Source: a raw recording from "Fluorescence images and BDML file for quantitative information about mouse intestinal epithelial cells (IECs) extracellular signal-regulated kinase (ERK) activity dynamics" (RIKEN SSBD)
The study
Mouse small-intestinal organoids expressing EKAREV-NLS, a nuclear FRET sensor of ERK activity, were imaged before and after EGFR and/or ErbB2 inhibitors. The baselines provided cover one Apc-delta716 adenoma-derived organoid and two normal organoids given the Wnt activator CHIR99021; post-drug runs are not included.

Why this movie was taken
It is the baseline before ErbB2 inhibitor for one normal organoid, in Matrigel after 24 h in EGF/Noggin/R-spondin medium with 5 µM CHIR99021. No drug is added during the movie. Left, grey: sensor brightness (CFP+FRET), showing nuclei. Right: FRET/CFP ratio, blue (0.81, lower ERK activity) through cyan, green and yellow to red (1.56, higher), dimmed by brightness; colours do not compare between movies. Top: maximum projection of 16 planes 4 µm apart, ratio taken from the brightest plane. Bottom: plane 5 alone. Two-photon, 840 nm; 0.497 µm/pixel; 5 frames, 60 s apart, 0 to 4.0 min. Lightly smoothed, drift not corrected. CFP/FRET channel order is inferred. Colour outside nuclei (debris, autofluorescence) does not report ERK. The recording was not chosen for what it shows and may be uneventful.

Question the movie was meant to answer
Before any inhibitor, what is the ERK activity of individual nuclei in this organoid, and does it differ between nuclei or change over 4 min?

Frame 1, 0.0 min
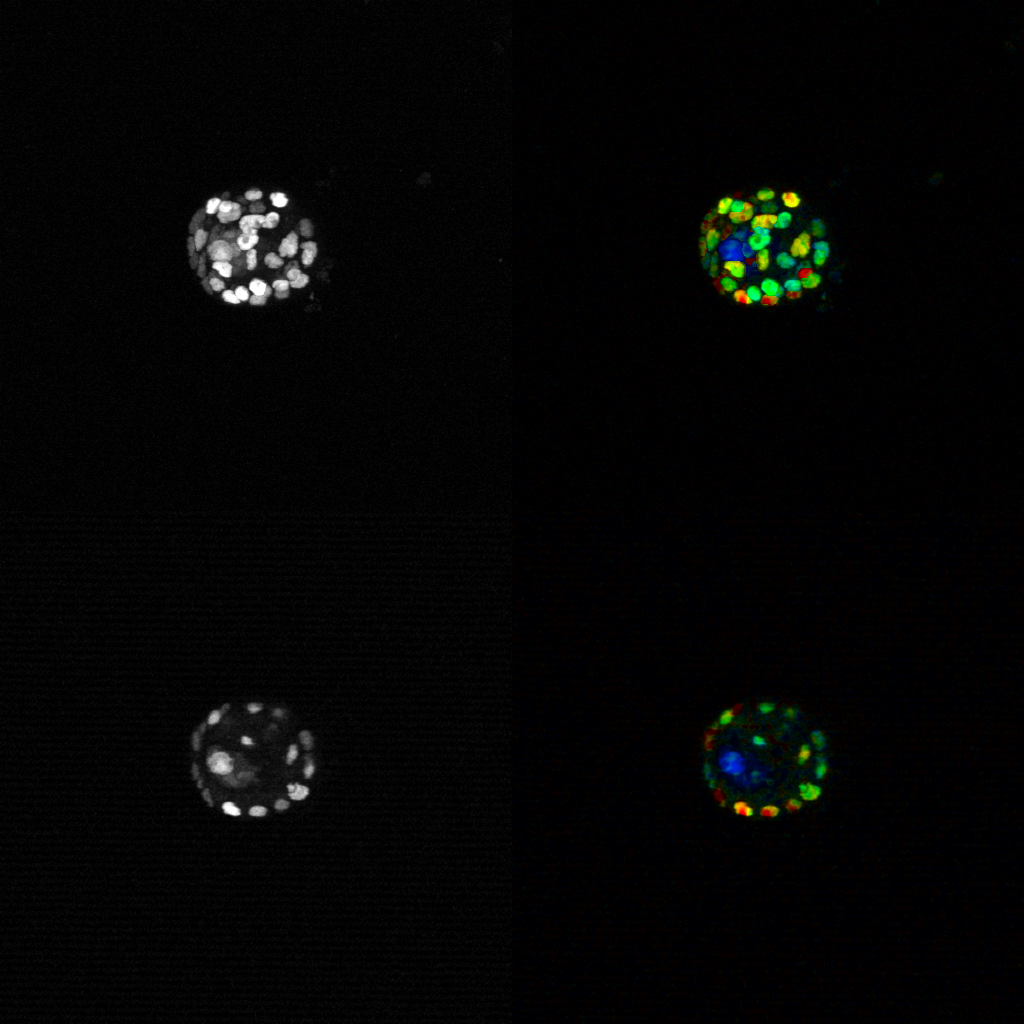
This organoid is a hollow ball of mouse intestinal epithelium: in the single plane, one layer of nuclei rings a lumen, and no crypt buds protrude. That cyst-like form fits CHIR99021, which blocks GSK3 and stabilises β-catenin, probably keeping many cells progenitor-like.

EGF in the medium, and ligands the cells may make themselves, activate EGFR. ErbB2 binds no known ligand and signals mainly by pairing with other ErbB receptors. Both feed Ras, Raf, MEK and ERK, and active ERK in the nucleus phosphorylates EKAREV-NLS, raising FRET/CFP. Other work on intestinal epithelium assigns the steady ERK level largely to ErbB2 and transient pulses to EGFR. This drug-free baseline is the reference for testing ErbB2's contribution.

ERK activity is already uneven: most nuclei have intermediate ratios, while a few at the periphery are near the top of the range, some right beside much lower neighbours. All share the same medium, so the difference probably arises within cells or from local ligand release, though dim or overlapping nuclei give less reliable ratios. One frame cannot separate a pulse from a lasting high state. The large, low-ratio body inside the lumen is probably shed, dying cells or autofluorescent material, so I would not read it as low ERK.

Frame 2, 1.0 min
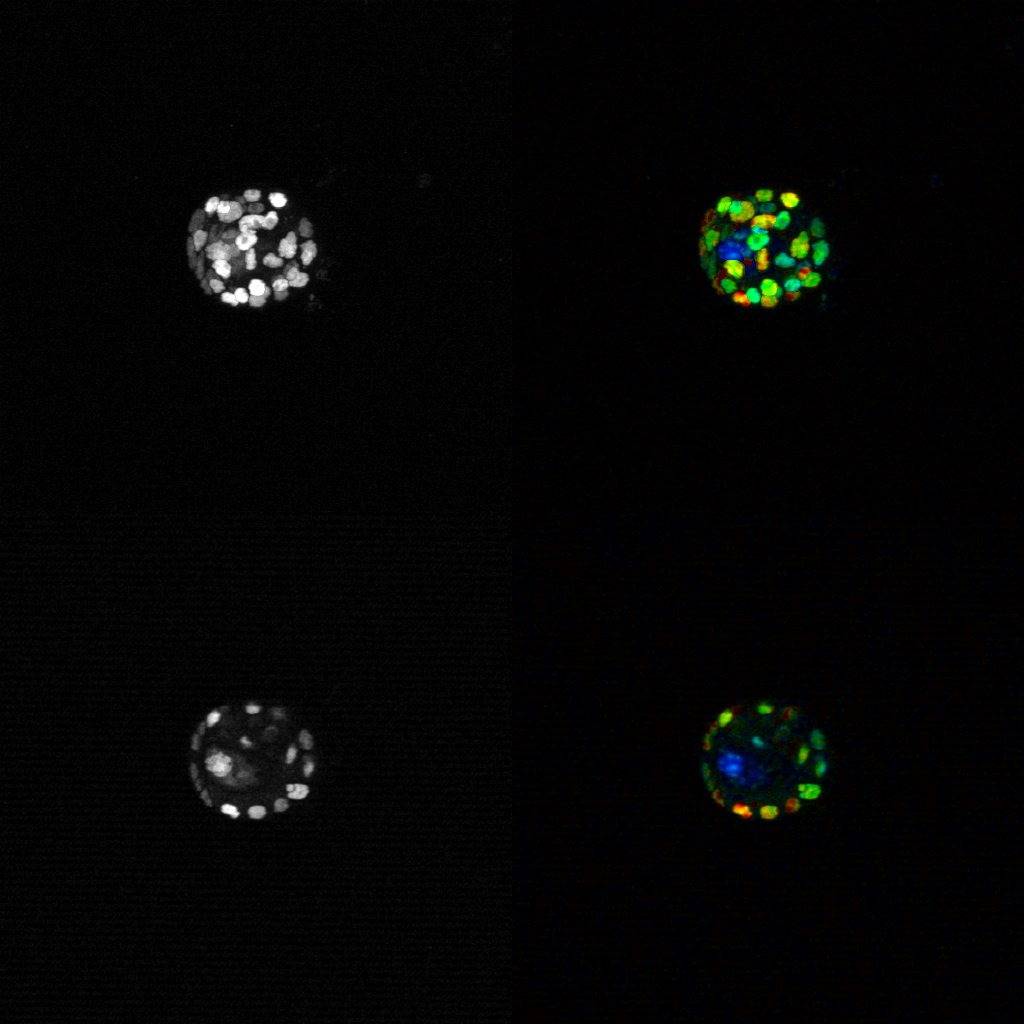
Over this minute the organoid largely holds its pattern of ERK activity: most nuclei keep their rank, and strong differences between neighbours persist. Cells sharing the same EGF are therefore staying at different ERK levels for at least a minute, which favours cell-specific control of the pathway over flicker, though a slow pulse would look the same.

A few nuclei are moving within that pattern, in both directions. One high-ratio nucleus at the organoid's lower edge falls from about 1.48 to 1.37 in both the projection and the single plane, while the high nuclei on either side of it in the single plane stay high. If real, the fall would mean phosphatases are outpacing ERK in that cell, dephosphorylating the sensor as activity wanes. Two nuclei rise by about 0.1, in the projection only: an elongated one that overlies the lumen, and a bright one lying just inside the falling cell. ERK may be starting to gain on phosphatases there. The bright nucleus rises in all its parts, though unevenly. A slight shift in focus could also change these ratios, so two time points do not establish a pulse.

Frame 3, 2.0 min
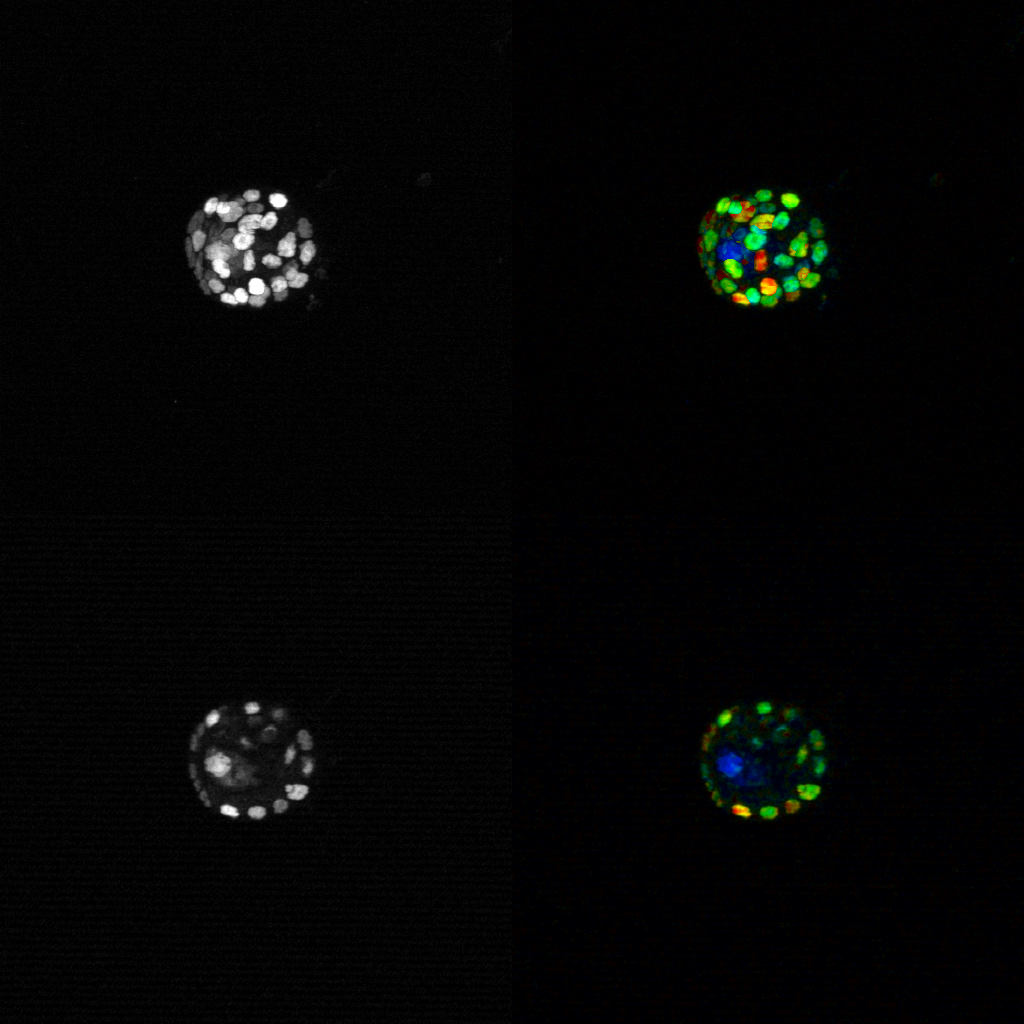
Individual cells are changing ERK activity in opposite directions while most of the epithelium stays near its baseline. The elongated nucleus overlying the lumen rises again, to about 1.49, and the bright nucleus near the lower edge jumps from an intermediate ratio to about 1.43. The nucleus just outside it in the projection, the one already falling, drops further, to about 1.2, in both the projection and the single plane. For all three this is a second step in the same direction, which makes random flicker less likely. A large nucleus in the upper wall also rises, but patchily.

A rise within a minute fits rapid phosphorylation of the sensor by ERK, and the fall fits phosphatases regaining the upper hand. The contrast between nearby cells argues against a shared change in medium or illumination. In other epithelia, shed EGFR ligands pass activation to a neighbour (PMC6387119); that is only a guess here, and the bright nucleus is missing from the single plane that holds the falling one, so the two may not touch. A sharp seam across the bright nucleus suggests its ratio combines different planes, so the size of its jump is uncertain, although both halves rise.

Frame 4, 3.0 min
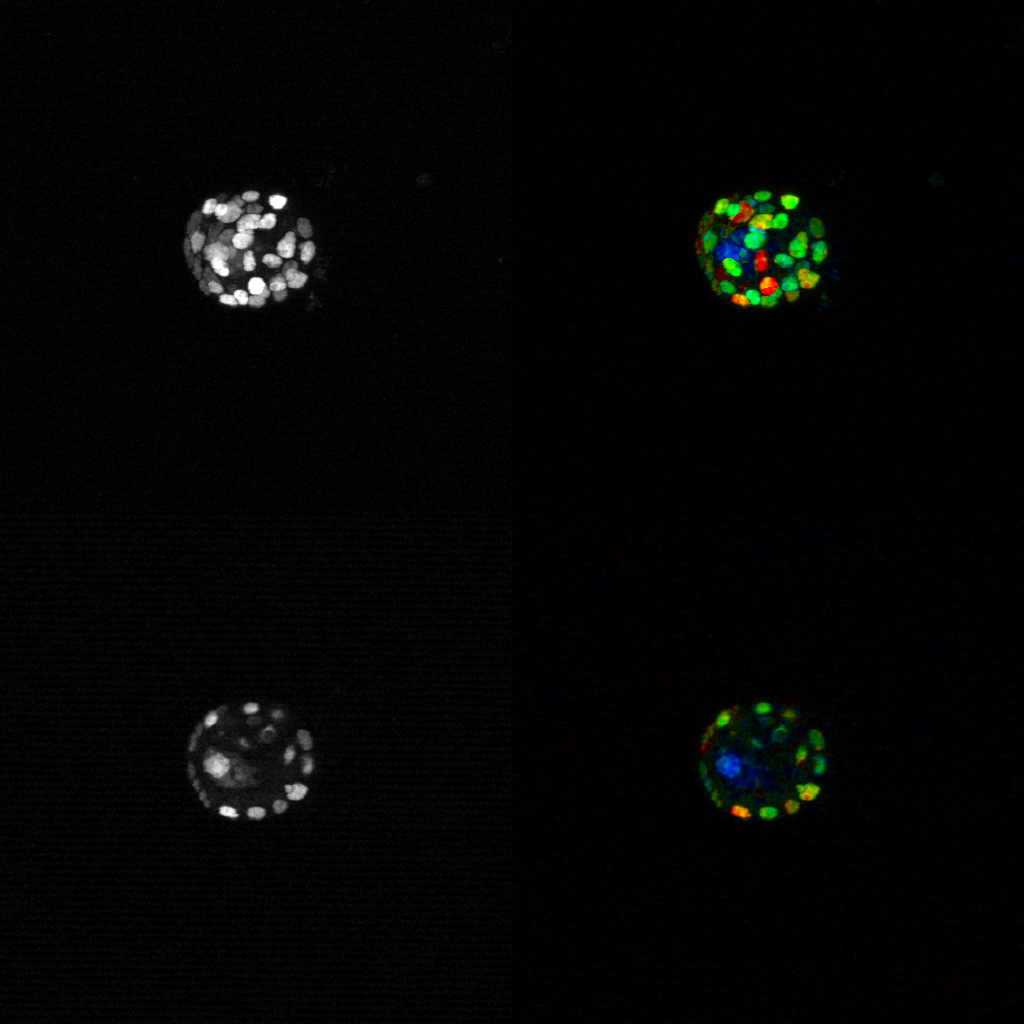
ERK activity is still climbing in several separate cells while the falling one steadies. The best-supported rise is new: a nucleus at the lower rim, on the side away from the luminal body, goes from about 1.22 to 1.33 in both the projection and plane 5, so one cell's balance has tipped toward ERK without a change of plane to explain it.

The bright nucleus that jumped last minute climbs again, close to the top of the range. Even its lower-ratio part now exceeds anything it showed at the start, so a change in sampled plane is unlikely to explain the whole rise, and it looks more like the upstroke of a pulse, or a step up, than flicker. The elongated nucleus edges up and the large upper-wall nucleus rises again. The bright and elongated nuclei are absent from plane 5, so they sit in the shell above or below it.

The falling cell has levelled off near 1.2, as if kinase and phosphatase activity on the sensor are balancing again, without dropping to the bottom of the range. A bright nucleus overlapping the luminal body declines slightly in the projection. These separate time courses suggest cell-by-cell control, probably of receptor or Ras–Raf input, but cannot tell EGFR from ErbB2.

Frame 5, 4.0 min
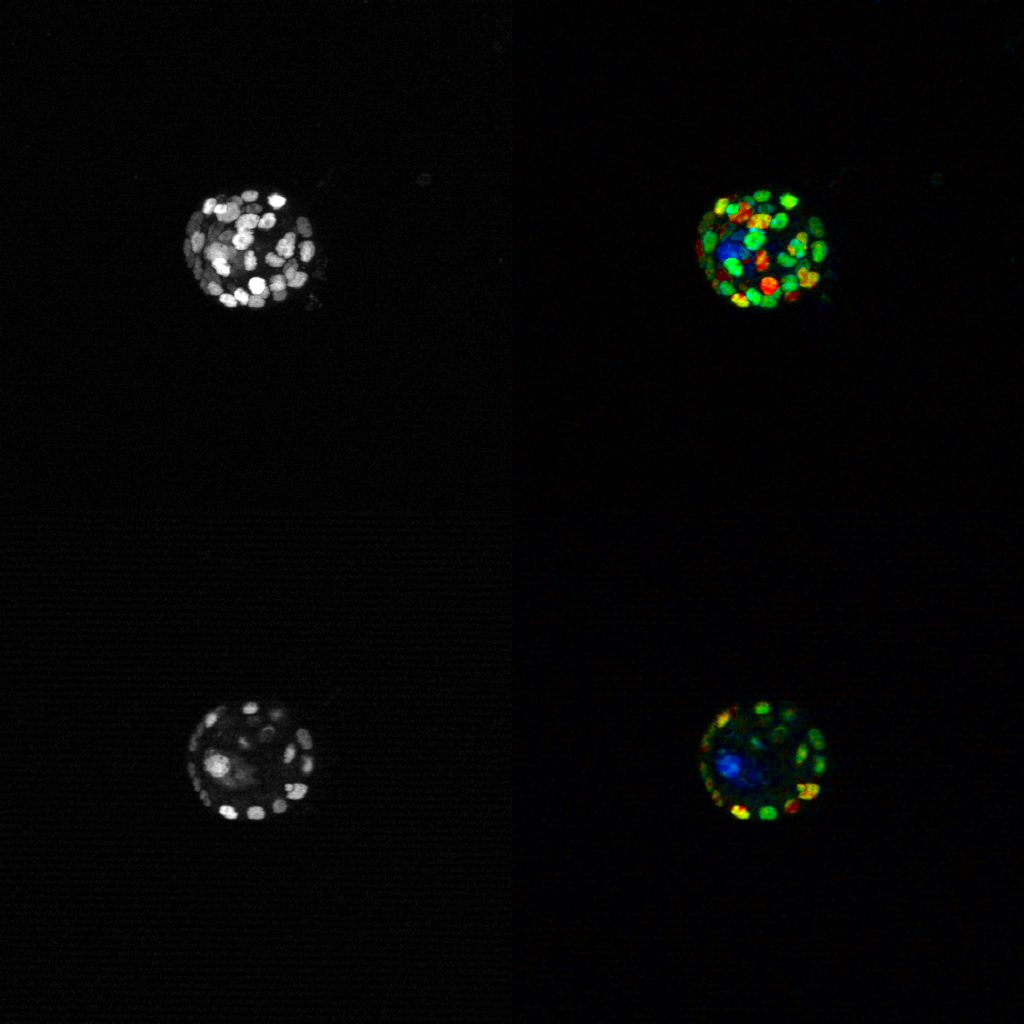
The fastest riser has reached a plateau: the nucleus that climbed until 3 min now holds near 1.5, as if ERK and phosphatases were balancing at a new, higher level. The elongated nucleus also stays high but eases slightly. Neither returns to baseline, and ERK pulses last about 15 min in cultured keratinocytes (PMC7395546) and 20–30 min in mammary epithelial cells in low EGF (PMC6387119), so four minutes cannot separate pulses from lasting steps.

Along the lower edge, the lower-rim nucleus rises a second time, to nearly 1.4 in both the projection and plane 5, so its ERK activity is climbing steadily. A high nucleus slips to upper-intermediate and a dim one rises to high, again in both views; these are single steps, and the dim nucleus was already high earlier and has a noisy ratio. The levelled-off cell between them barely changes, which argues against a wave passing cell to cell. Patchy ratios in overlapping nuclei elsewhere probably reflect mixed planes.

Over four minutes, then, the organoid's average ERK activity is steady, but its cells are not: about half of the trackable nuclei in the projection shift by at least 0.1 at some point, some up and some down. ErbB2's share remains untested without inhibitor.

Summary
This organoid is a closed ball of intestinal epithelium around a lumen. ErbB receptors, probably driven by EGF and the cells' own ligands, feed Ras–Raf–MEK–ERK. Nuclear ERK phosphorylates EKAREV-NLS and phosphatases reverse it, so each ratio reports that balance.

Cells differ strongly from 0 min, even between neighbours. One lower-edge nucleus falls from about 1.48 to 1.2 between 0 and 2 min, then levels off. A bright nucleus just inside it in the projection rises from 1.15, starting by 1 min, nears 1.5 at 3 min and stays there at 4. An elongated nucleus overlying the lumen rises from 1.31 to about 1.53 at 3 min, then eases.

Other cells drift. A nucleus at the upper rim declines until 3 min, one near the luminal body declines from 1 to 4 min, a large upper nucleus rises from 1 to 3 min, and one at the lower rim rises from 2 to 4 min. The organoid shows no shared rise or fall, its mean ratio stays near 1.25, and it keeps its form.

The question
The movie answers this partly. ERK activity clearly differs between nuclei: every frame shows intermediate nuclei beside high ones, in the projection and in plane 5. It also changes: about half of 21 nuclei trackable in the projection vary by at least 0.1, against typical one-minute steps of 0.03–0.05, though overlap and focus inflate some of these. The best evidence is the lower-edge nucleus falling from 0 to 2 min in both views, and the lower-rim nucleus rising from 1.22 to nearly 1.4 between 2 and 4 min in both. The fastest riser is seen only in the projection, where mixed planes can alter a ratio, but nearly all of that nucleus ends well above its starting range, so the rise is convincing.

None of the well-resolved nuclei completes a rise and return. Pulses elsewhere last about 15 min in keratinocytes (PMC7395546) and 20–30 min in mammary cells in low EGF (PMC6387119), so pulses and lasting steps remain indistinguishable. Absolute ERK activity and ErbB2's share cannot be judged.

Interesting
1. Two lower-edge nuclei lying side by side in the projection change in opposite directions from 0 to 2 min. This could be chance timing of independent pulses, or a signal passed as the first cell's activity wanes. I am fairly sure of the pattern, but not of any link: the riser is absent from the plane holding the falling cell, so they may not touch. Longer 3D imaging with neighbour cross-correlation, with and without a metalloprotease inhibitor to block ligand shedding, would test it.

2. Some cells change within one to three minutes while others drift throughout. Fast pulses may sit on a slowly shifting basal level, perhaps under different receptors. I have low to moderate confidence. General bleaching is an unlikely cause, since sensor brightness and mean ratio barely change, but focus drift could mimic slow declines. Tracking nuclei in 3D for an hour before separate EGFR and ErbB2 inhibition would test this.

3. Nuclei in the wall nearest the luminal body are thin, flattened and dim, while those opposite are plumper and brighter. The epithelium may be stretched there, or the cells may differ in state. The shape difference is fairly clear in plane 5, but its cause is a guess. Membrane and lineage staining, plus lumen deflation, would help.

